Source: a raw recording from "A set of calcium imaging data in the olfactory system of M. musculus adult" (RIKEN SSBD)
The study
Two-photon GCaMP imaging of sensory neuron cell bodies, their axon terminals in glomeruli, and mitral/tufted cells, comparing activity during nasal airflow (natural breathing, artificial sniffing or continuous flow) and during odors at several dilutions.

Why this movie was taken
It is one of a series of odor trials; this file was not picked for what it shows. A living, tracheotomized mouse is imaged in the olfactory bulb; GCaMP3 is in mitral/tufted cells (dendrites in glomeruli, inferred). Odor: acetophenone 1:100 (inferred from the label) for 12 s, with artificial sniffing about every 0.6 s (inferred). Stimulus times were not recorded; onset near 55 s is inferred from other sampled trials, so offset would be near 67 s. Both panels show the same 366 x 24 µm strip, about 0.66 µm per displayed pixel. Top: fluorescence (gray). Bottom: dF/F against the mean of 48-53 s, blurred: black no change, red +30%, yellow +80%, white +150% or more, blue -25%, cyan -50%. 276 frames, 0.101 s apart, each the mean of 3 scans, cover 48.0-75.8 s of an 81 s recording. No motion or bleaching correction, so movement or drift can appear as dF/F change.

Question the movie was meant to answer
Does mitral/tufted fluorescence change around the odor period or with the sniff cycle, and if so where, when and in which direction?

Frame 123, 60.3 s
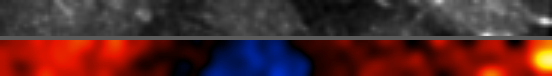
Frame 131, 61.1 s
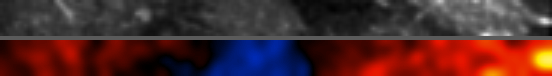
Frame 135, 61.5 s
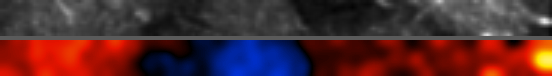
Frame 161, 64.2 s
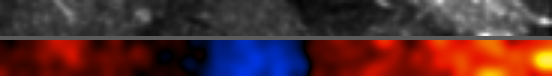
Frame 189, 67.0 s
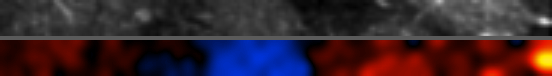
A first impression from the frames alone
Strongly excited glomerulus flips to a flat low-calcium state that outlasts the odor by about 7 s. Seen: the mitral/tufted tuft passes 150% above baseline, collapses within about 4 s, crosses below baseline near 59.7 s and then holds 16-23% below, under its lowest pre-odor level. It hardly fluctuates there, although before odor it swung by over 20%. It starts to recover only after 74 s, while both neighbours keep firing during the odor. Known: output-cell suppression often accompanies reduced glutamate input in comparable work (PMC8059884). Inferred: the same glomerulus reports odor onset as excitation and later odor as loss of ongoing firing. Sensory adaptation or depolarization block, presynaptic GABA-B inhibition, or postsynaptic inhibition could each cause this. Notes say three other trials reach almost the same floor, which makes drift unlikely.

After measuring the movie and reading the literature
Strongest-responding glomerulus goes quiet while odor continues
In four of four recordings of one mouse smell-processing unit, a very strong response to a 12-second odor fades within about four seconds to below the resting level and begins to recover only about seven seconds after the odor is thought to end; why is untested.

What cannot be settled comes first. Cause needs sensory-input imaging, dilutions, blanks or receptor block, none of which is available; the source paper could not be opened; and all evidence is one glomerulus, probably one animal.

What is seen, in 4 of 4 trials: the glomerulus most strongly excited by acetophenone is the one that is lost. In the main movie it rises to at least +312%, fades over about four seconds, crosses its resting level at 59.7 s, and lies about 28% below rest late in odor and 34% below just afterwards. Both panels give the same crossing time, and 13 of 13 strips across it fall below their own pre-odor minimum in every trial. An upturn appears near 74 s, about seven seconds after inferred odor end, in 4 of 4; only 1 of 4 regains its pre-odor minimum before the excerpt ends.

The low state is quiet: relative fluctuation falls from 0.106 to 0.024 and then 0.014, while the right glomerulus shows 0.105 in the same late-odor frames. The level reached after odor is 35.0-36.9 units although starting levels range from 56.5 to 67.5. I infer that rest includes variable ongoing activity and the floor is near the silent level. Against full silence, the trace drops again when odor ends and a small sniff ripple remains; the ripple keeps the right neighbour's phase and may be scattered light.

Averaging three scans cannot create this, lateral shifts are at most 0.25 um, and recovery argues against bleaching. A small axial shift is not strictly excluded, since there is no structural channel.

Two corrections to the first reading: the loss is graded rather than a flip, slower than the neighbours' off-decay (0.96-1.21 against 0.26-0.60 s); and undershoot is not unique, since the right glomerulus drops 27-33% after odor in 4 of 4.

Sensory-neuron adaptation or spike failure is the most economical cause (about 50%). Glutamate imaging shows stronger adaptation at higher concentration and M/T suppression accompanied by reduced glutamate (PMC8059884). But uniform habituation regardless of strength, bulbar adaptation, prolonged acetophenone-evoked inhibition and the neighbour's undershoot keep inhibition open (about 33%).

Nearest opened paper is PMC8059884, which already reports adapting and biphasic glomeruli. What is left as new is narrow: the 12 s time course, the repeatable floor and its persistence after odor in this one glomerulus. These files appear to belong to a figure supplement, so even that may already be plotted.

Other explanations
1. Circuit inhibition (intraglomerular, interglomerular, granule-cell, or presynaptic GABA-B), about 33%. For: right glomerulus undershoots after odor in 4 of 4 and dark neuropil too; prolonged acetophenone-evoked mitral inhibition in M71 transgenics (PMC4919110). Against: no visible change in either neighbour at the 59-60 s crossing. Not excluded.

2. Intrinsic M/T silencing, about 10%. Afterhyperpolarization: deepest silence follows the largest response; but several seconds at floor under continuing odor is long. Depolarization block of M/T cells: should hold calcium up rather than below rest (inference).

3. Indicator or display effect, about 4%. Floor flatness may partly be an indicator floor, but values near 36 are far above dark regions (about 5.7), and the right end tuft, driven to +280%, returns close to baseline (-2% to +10% at 67.5-70 s) without a comparable floor.

4. Motion, axial focus or bleaching, about 3%. Lateral shift at most 0.25 um in 4 trials; recovery begins in 4 of 4. No structural channel, so a small axial shift is not strictly excluded.

Odor supply fading as sole cause: excluded, right glomerulus stays sniff-modulated to about 67 s in 4 of 4.

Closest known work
Nearest opened: PMC8059884 (passages). Same: inhalation-driven glutamate transients turn highly adapting at higher concentration; biphasic excitation-suppression in 26 of 748 (3.5%) glomerulus-odor pairs; M/T suppression often with glutamate below baseline. Differs: 2-4 s odors, and no seconds-long low state after odor in the passages read. Left as new: the 12 s time course, with crossing at about 4-5 s, a similar floor in 4 of 4 trials, and persistence for about 7 s.

PMC4585128 (passages): GCaMP2, 30 s odor; weaker later responses, attributed to the periphery. Differs: uniform across strengths, tested minutes later; no below-baseline state in passages.

PMC5951802 (passage): responses rise then slowly decrease until offset; no crossing below baseline in passages.

PMC8474650 (passages): 18 of 500 output measurements switch polarity across repeated pulses, 9 of 500 suppressed. Differs: across pulses.

PMC11908152 (passages): more sensitive glomeruli are more non-monotonic, explained by inhibition and stated not to be rapid adaptation.

PMC4919110 (passages): prolonged mitral inhibition by acetophenone in M71 transgenics; different mouse.

Not opened: Lecoq et al. 2009 (PMC6666444, not in open collection), fast peripheral adaptation at high concentration as cited in a check, likely the true closest; Patterson et al. 2013 odor afterimage, a recalled lead, not readable.

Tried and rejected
Could projection, averaging or excerpting produce it? Each frame is the mean of 3 scans (0.101 s), which lowers noise equally throughout and cannot turn excitation into a low state; the right glomerulus is sampled alike and still fluctuates. It is a single plane, 24 um tall strip, so out-of-plane parts of the glomerulus are unseen. The 5 s baseline window sets the percentages but not the result: all 13 strips fall below their own pre-odor minimum in 4 of 4 trials. The excerpt ends at 75.8 of 81 s, so full recovery is cut off. Clipping affects only the peak.

Rejected: lateral drift; bleaching (recovery, steady landmark); slow indicator decay; insensitive flatness measure. 'Flip' as a word: the loss is graded. Withdrawn from my earlier version: complete silence as shown, since a small ripple and a further drop at odor end remain.

